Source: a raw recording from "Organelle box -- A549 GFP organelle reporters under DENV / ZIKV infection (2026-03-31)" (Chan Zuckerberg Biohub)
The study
Live human lung adenocarcinoma cells (A549), each well carrying one GFP-tagged organelle marker, were imaged every 6 h under dengue infection, Zika infection or no infection (two control wells). With this marker there are 9 dengue fields, 9 Zika fields and 18 uninfected fields.

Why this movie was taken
It is one field of dengue well C1, recorded as part of this systematic survey and not selected for what it shows. Left panel: GFP-SEC61B, a marker for endoplasmic reticulum, as a maximum projection that may not span the whole cell depth. Right panel: label-free phase of the same field, one plane, reconstructed from brightfield. There are only 4 frames, at 0, 6, 12 and 18 h after the first; filming began a few hours after virus was added, at an unstated dose. Scale 0.352 µm per pixel, each panel about 210 µm wide. Contrast is fixed across the set, with gamma 0.7; the brightest parts can saturate. There is no correction for bleaching, drift or focus. No channel reports which cells are infected, and cells can move, divide or detach unseen between frames. Fields of one well may overlap and are not independent replicates.

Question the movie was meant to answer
In a well given dengue virus, do the distribution and brightness of the SEC61B signal, or the shape and number of the cells, change over 18 h, and does any change differ from that in uninfected wells?

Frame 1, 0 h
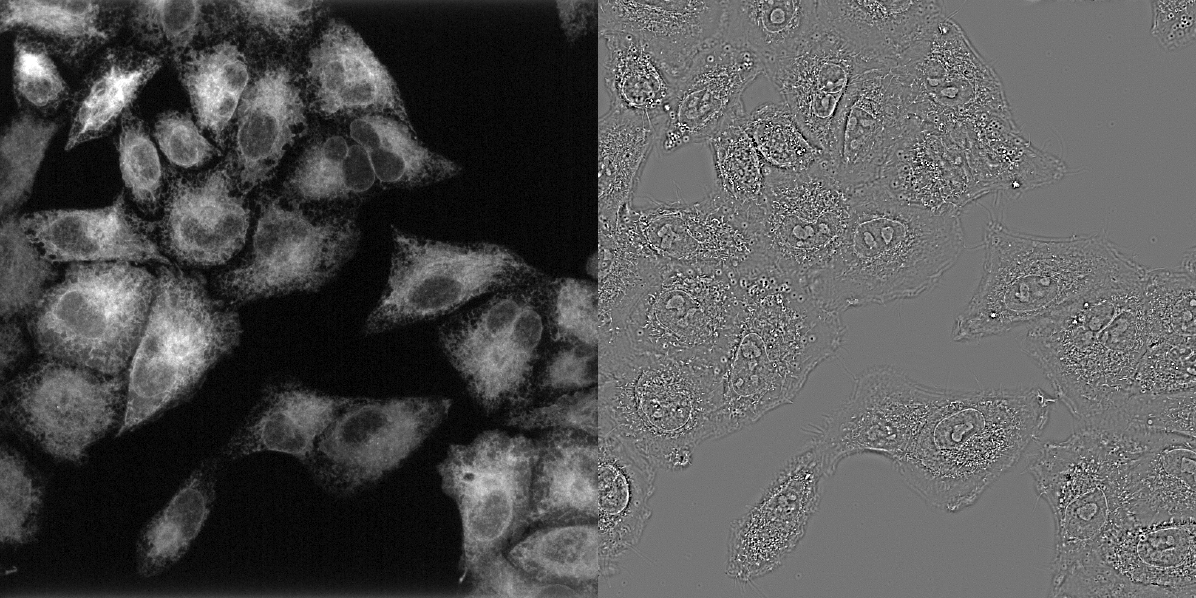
These A549 lung epithelial cells carry a GFP tag on SEC61B, a subunit of the channel that passes newly made proteins into or across the endoplasmic reticulum (ER) membrane. The marker therefore shows the ER itself: the nuclear envelope, dense membrane around it, and a tubular network reaching the cell edge. Dengue depends on this organelle. In other work, its genome is translated at the ER as one polyprotein, threaded in through SEC61, and viral proteins then fold the membrane into replication vesicles, usually near the nucleus. The experiment asks whether that takeover becomes visible as a change in ER distribution, marker level, or cell shape and survival.

A few hours after virus was added, the cells look healthy. They are flat and attached in loose islands with open substrate between them, and phase shows broad thin margins, clear nucleoli and granular cytoplasm. SEC61B outlines the nuclei and thins into a fine peripheral mesh. Several cells hold a denser ER mass beside the nucleus, but thicker cytoplasm there would give the same picture in a projection, so it does not mark infection. Brightness varies between cells, probably from differing expression and thickness, and some have lobed or multiple nuclei. This is the baseline; who is infected is unknown.

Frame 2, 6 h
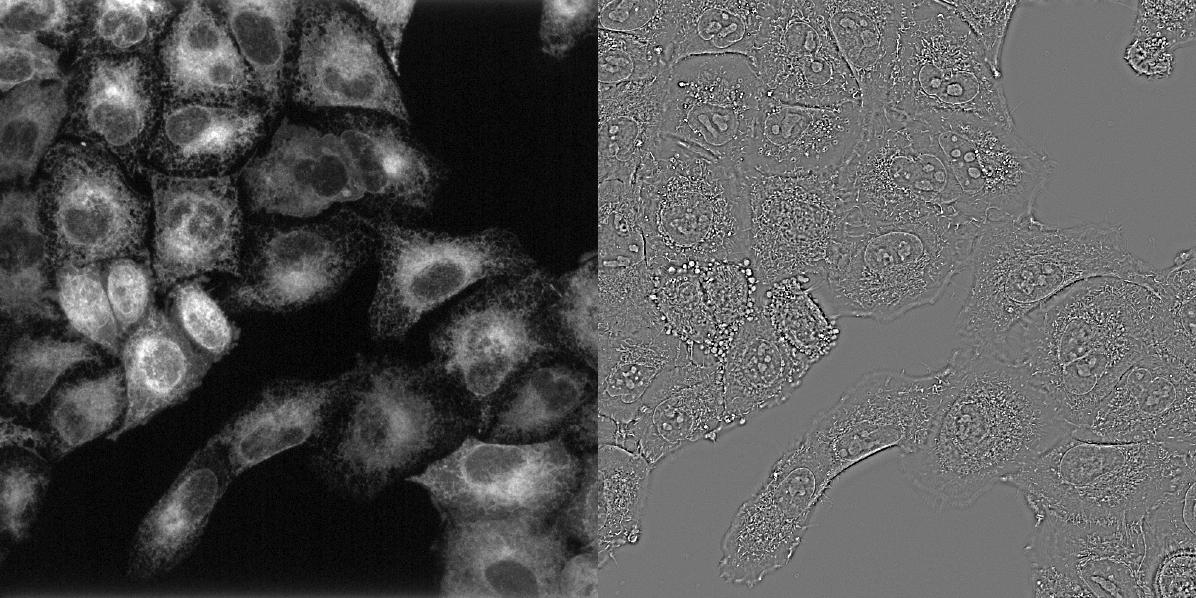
The cells have kept crawling and spreading, so the loose island has closed most of its internal gaps and the lower chain now nearly joins its neighbours. They remain mostly flat, with clear nucleoli and a SEC61B mesh to their edges, so there is no general loss of cells or collapse of the ER.

At the island's edge, two broad, bright cells have become four: three compact and one flatter, all bright. Both parents have probably divided unseen. Together the four cover about a quarter less area, yet their summed SEC61B signal is nearly unchanged, so their brightness reflects ER packed into smaller, thicker bodies more than new protein. The compact ones carry beaded margins of round blebs or vesicles. Compact uninfected cells show the same beading, so it fits respreading daughters and is no sign of infection by itself.

Elsewhere, several cells hold a more concentrated ER patch beside the nucleus, with a thin, dim mesh outside it. Compact patches of this strength are already somewhat more common here than in three uninfected fields at this time (6 against 0 or 1 per field). Dengue replication sites would gather there, but so does ER in spreading cells, and at 6 h the difference is small.

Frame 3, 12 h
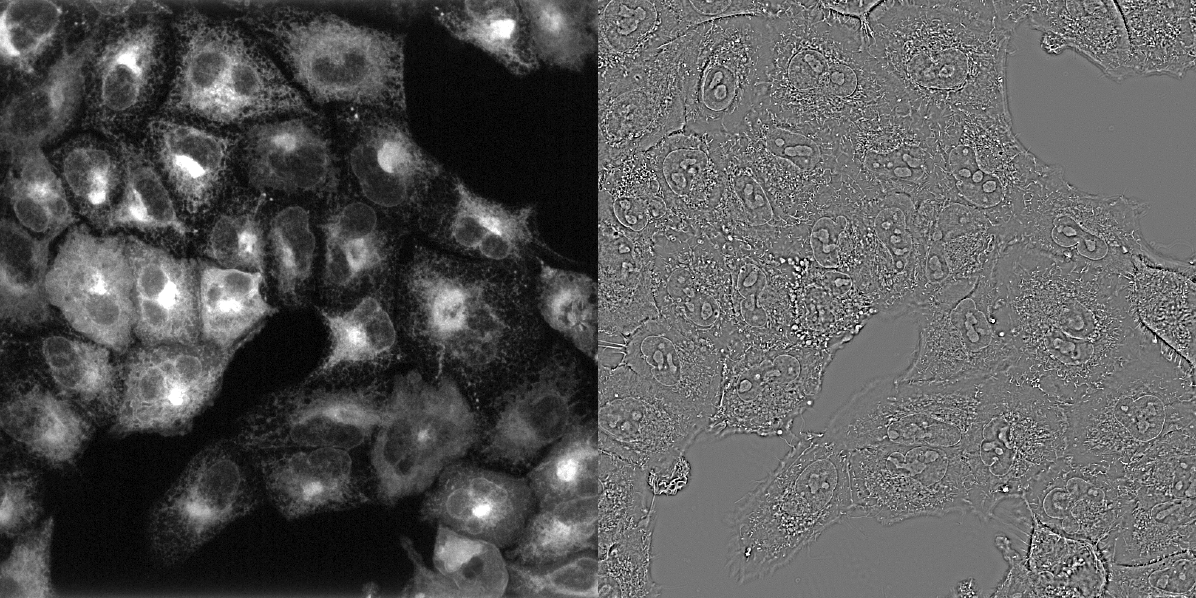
The ER in many cells is now being gathered into one compact mass beside the nucleus. At 6 h the accumulations were mostly broad and graded; now SEC61B forms sharp patches, typically about 35 µm², some saturated and a few ring-like around a dimmer centre, often nestled against an indented or lobed nucleus. The largest ring, about 15 µm across, belongs to a binucleate cell. About 23 such masses stand out, against 6 at 6 h, while three uninfected fields at this time have 0 to 4. Uninfected cells crowd together as well without forming them, so crowding is an unlikely cause. The timing and position fit the perinuclear compartments into which flaviviruses concentrate host ER (PMC10754076), though nothing here marks virus, and one projection cannot separate added membrane from thickness. A thin peripheral mesh persists in most cells, so this is local concentration rather than ER collapse. Some neighbours lack a mass, as uneven infection would predict; one of them has a smooth haze in place of the mesh.

Three of the four bright island cells have flattened, with far fewer blebs, which favours respreading over early death. The fourth is still compact and beaded. More, smaller cells now fill the central gap, probably through unseen division and migration, so the population still grows without widespread death.

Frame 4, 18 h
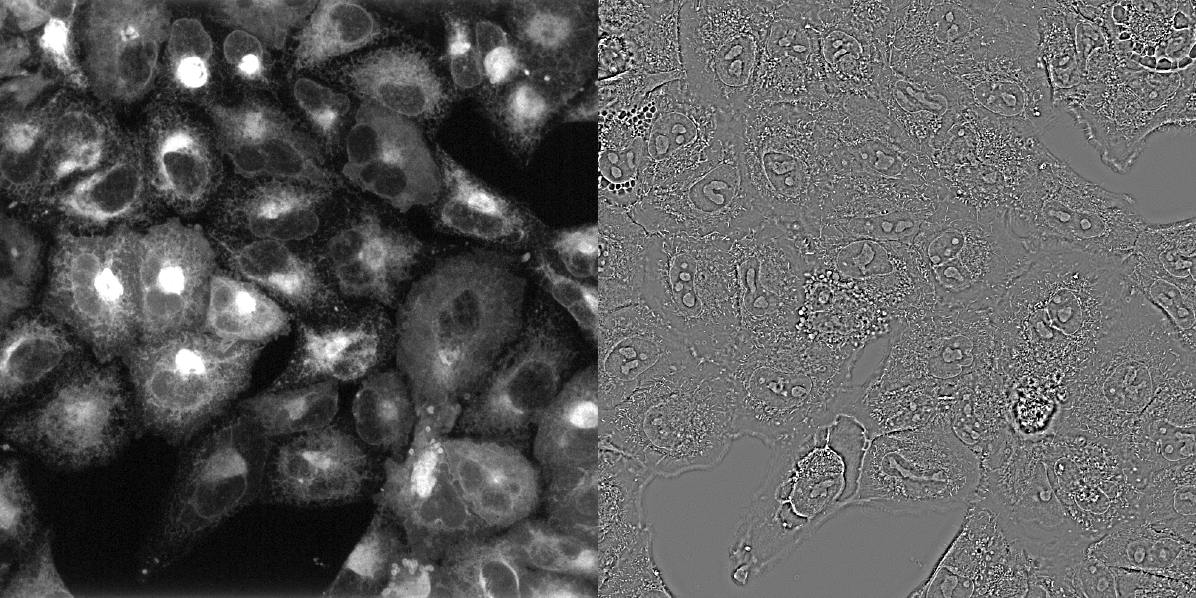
The juxtanuclear ER masses are now at their tightest: in a subset of cells SEC61B has become a rounded, saturated body pressed against the nucleus, most clearly in the four bright island cells and several near the upper border, while their peripheral mesh persists. About 30 masses stand out, against 0 to 2 in three uninfected fields. Uninfected cells with bright SEC61B form none, so high marker level alone is a poor explanation; virus-driven gathering of ER fits better, though no marker shows who is infected.

Other cells follow a different course. The binucleate cell that held the broad ER ring at 12 h is recognisable by its paired nuclei in the same place. Its mesh has given way to a uniform haze, and only a small ring remains. Several other cells share this smooth SEC61B, while neighbours in the same focus keep a sharp mesh. ER tubules may have converted to sheets or broken up; a later stage of infection is a guess.

Injury is local. A shrunken granular body, probably a dying cell, lies on that binucleate cell's margin, with weak SEC61B and a few bright beads. At the open edge one cell has drawn in around its nucleus, leaving a thin tail and clear compartments at both ends. Two cells near the field borders carry large vacuoles, and the compact island cell remains beaded. Most neighbours stay flat and attached.

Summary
The ER of these A549 cells makes and inserts membrane proteins through the SEC61 channel, and dengue is known to use this organelle for translation and replication. At 0 h SEC61B showed nuclear envelopes, graded perinuclear ER and a fine peripheral mesh in mostly flat, attached cells. By 6 h the cells had spread and closed gaps, and two bright cells at the island edge had become four, probably by division; their ER was packed into smaller bodies with beaded margins. Other cells held stronger patches beside the nucleus. At 12 h many cells had gathered ER into sharp, bright juxtanuclear masses, with a thin mesh persisting outside. By 18 h some masses were round and saturated, while a binucleate cell that had held a broad ER ring at 12 h showed only a haze and a small ring. The masses appear in other dengue fields and hardly at all in uninfected ones, so crowding, handling or bright marker alone explain them poorly. Virus-driven gathering of ER is the best-supported reading, in unevenly infected cells. The cells kept increasing. Injury was local and mostly late: one shrunken, probably dying cell, one drawn-in cell and a few vacuolated or beaded cells.

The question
Yes for SEC61B distribution. Compact masses brighter than 2.8 times their surroundings number about 2, 6, 23 and 30 at 0, 6, 12 and 18 h in this field. Two other fields of the dengue well go from 0 to 26 and 39 at 12 h, then 30 and 41 at 18 h. Three fields from the two uninfected wells never exceed 4. This agrees with live reporter cells, in which perinuclear ER signal rose over 20 h of dengue infection but not without it (PMC9640912). Overall brightness does not rise: mean SEC61B signal per area of cell falls slightly here (about 6%) as it does in the controls (5 to 13%), so the main change is redistribution, with saturation hiding the full height of the masses. Cell number and shape do not clearly differ: cover of the field increases in infected and uninfected fields alike, most cells stay flat, and beaded or vacuolated cells also occur without virus. All the dengue fields come from one well and may overlap, and no marker shows infection, so the difference is well supported between these fields but its cause in any single cell is not demonstrated.

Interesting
1. The four bright island cells all hold round ER masses at 12 and 18 h, and they occupy the place of two bright cells at 0 h. They are probably two pairs of sisters with inherited marker levels; whether they also inherited infection is unknown. Bright uninfected cells form no masses, so marker level alone is unlikely to be enough. Frequent imaging for lineage, then staining for dengue NS3 or double-stranded RNA, would test this.

2. Some masses sit in nuclear indentations, and some surround a dimmer centre at 12 h. Membrane might press on the nucleus or fill an existing hollow, since lobed nuclei were present at 0 h. Zika replication compartments converge beside the nucleus even without microtubules (PMC10754076), so gathering by the centrosome is not required. Confidence in the association is moderate, in a cause low. Three-dimensional imaging with centrosome and viral markers would help, and electron microscopy could distinguish replication membranes from stacked ER.

3. A binucleate cell, identifiable in all four frames, goes from a fine mesh with a large ER ring at 12 h to a smooth haze with a small ring at 18 h. Its ER may have turned from tubules into sheets or fragmented, perhaps as a later stage of infection. The change is fairly certain, its meaning unknown. Imaging every few minutes with luminal and membrane ER markers plus an infection reporter would tell.

4. Large vacuoles fill two cells near the field borders at 18 h. They could be swollen ER, as in the paraptosis-like death described for Zika (PMC6971992), or swollen endosomes; an uninfected cell also shows vacuoles, so they need not come from virus. Luminal ER and endosomal markers, followed with a death dye in infected and control wells, would distinguish these.

